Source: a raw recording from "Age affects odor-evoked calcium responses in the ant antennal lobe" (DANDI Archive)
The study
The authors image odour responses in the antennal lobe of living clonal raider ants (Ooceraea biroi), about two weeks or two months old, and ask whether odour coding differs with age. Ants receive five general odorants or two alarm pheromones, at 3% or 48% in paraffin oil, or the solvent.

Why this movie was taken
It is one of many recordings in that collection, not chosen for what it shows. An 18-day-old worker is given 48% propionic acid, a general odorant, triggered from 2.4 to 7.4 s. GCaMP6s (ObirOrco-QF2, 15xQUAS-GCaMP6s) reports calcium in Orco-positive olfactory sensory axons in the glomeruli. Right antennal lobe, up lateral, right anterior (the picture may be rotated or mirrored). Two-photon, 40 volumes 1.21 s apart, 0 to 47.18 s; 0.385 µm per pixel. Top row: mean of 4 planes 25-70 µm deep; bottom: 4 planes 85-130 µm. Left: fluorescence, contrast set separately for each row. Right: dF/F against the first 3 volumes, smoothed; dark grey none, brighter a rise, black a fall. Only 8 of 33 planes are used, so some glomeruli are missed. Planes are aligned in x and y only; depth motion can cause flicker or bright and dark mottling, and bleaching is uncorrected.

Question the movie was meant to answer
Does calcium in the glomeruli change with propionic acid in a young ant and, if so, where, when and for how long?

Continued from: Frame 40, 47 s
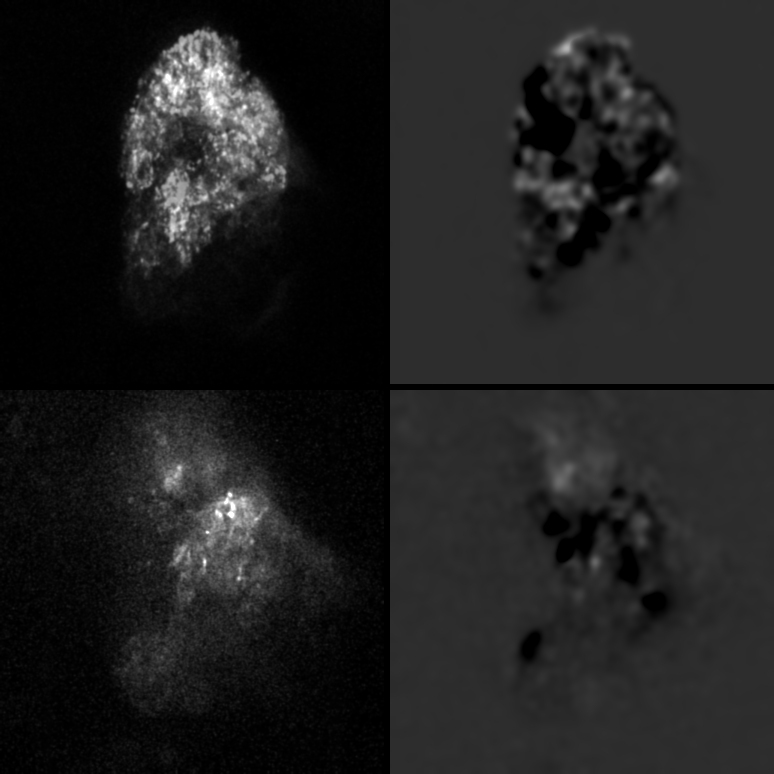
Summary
In the ant antennal lobe, axons of Orco-positive sensory neurons that share a receptor generally converge on one glomerulus. Odour-driven spikes let calcium into their terminals, and GCaMP6s reports that calcium. At 0 s the axons outlined packed resting glomeruli around a dim core that was probably unlabelled neurite or tract. Around 2 to 4 s the lobe shifted, probably in depth, and it partly returned by 5 s. No glomerulus brightened sharply during the odour command. Instead, superficial fluorescence fell broadly, to about 12% below the start by 8 s, 21% by 12 s and 25% at its lowest, near 14 to 15 s. It then recovered gradually to about 13% below at 24 s and 8% below at 33 s, where it levelled off. Meanwhile the lobe rocked through the imaged planes: losses at the medial tip shrank and spread while glomerular rings appeared and vanished. The lateral glomeruli and anterior-lateral flank returned to about their starting level, whereas a posterior-lateral patch beside the core and a band anterior to it did not. The glomerulus medial to the core stayed modestly raised from about 15 s, and a diffuse deep lateral rise came and went after 34 s.

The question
Yes, calcium probably changes with propionic acid, but as a decrease. I saw no calcium rise attributable to the acid in the sampled Orco-positive axons. The decrease covers most of the superficial cluster, becomes clear as the odour command ends, is deepest about 7 s later and has largely relaxed by about 33 s. The deep planes dimmed too, to about 18% below the start by 18 s, with little recovery. Volumes with closely matching anatomy show both the fall and the superficial recovery, and bleaching cannot reverse, so neither movement nor bleaching explains the main course. The same ant's other propionic acid trial and trials in two other ants show similar falls (median about 18 to 22% at 11 to 16 s, against 7% with ethylpyrazine in another ant), although recovery varies. In this ant 3-hexanone roughly doubled superficial fluorescence, so the axons and sensor could report a rise. No solvent trial was checked, so an effect of the puff itself is not excluded. Movement, a baseline that includes the shift at 2 s, and unsampled glomeruli could hide a weak or local rise.

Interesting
1. The superficial axons dimmed around the end of the odour command and recovered over about 20 s. This might reflect GABAergic presynaptic inhibition, or acid silencing spontaneous antennal firing; in flies both forms of odour-evoked inhibition are known (PMC6957311, PMC5676773). Confidence is moderate for a true decrease linked to the odour, and low for its cause. Solvent trials, a calcium-insensitive co-label, GABA receptor blockers and antennal recordings would separate these.

2. The glomerulus medial to the core stayed about 20% raised in both depth positions. Prolonged firing is possible, but its changing outline makes residual displacement likelier. Its flat interior may also be saturating the detector. Confidence is low to moderate that the rise is more than the back-and-forth shift, and low that it is neural. Repeated trials at lower gain with full-depth tracking would test it.

3. The posterior-lateral patch stayed about 30% down while its neighbours recovered, and a similar dark patch remained beside the core in the other three propionic acid recordings but not with ethylpyrazine. Lasting suppression of some receptor classes is possible, as is displacement. Confidence is low. Longer recordings and matched glomerular maps would test it.

4. The lobe rocked repeatedly, with two reversals within about 6 s near 36 to 41 s. Muscle contraction or haemolymph pumping could drive this. Confidence is moderate to high for movement and low for its cause. Faster imaging with a structural marker, alongside video of the antennae, mouthparts and abdomen, could identify the source.

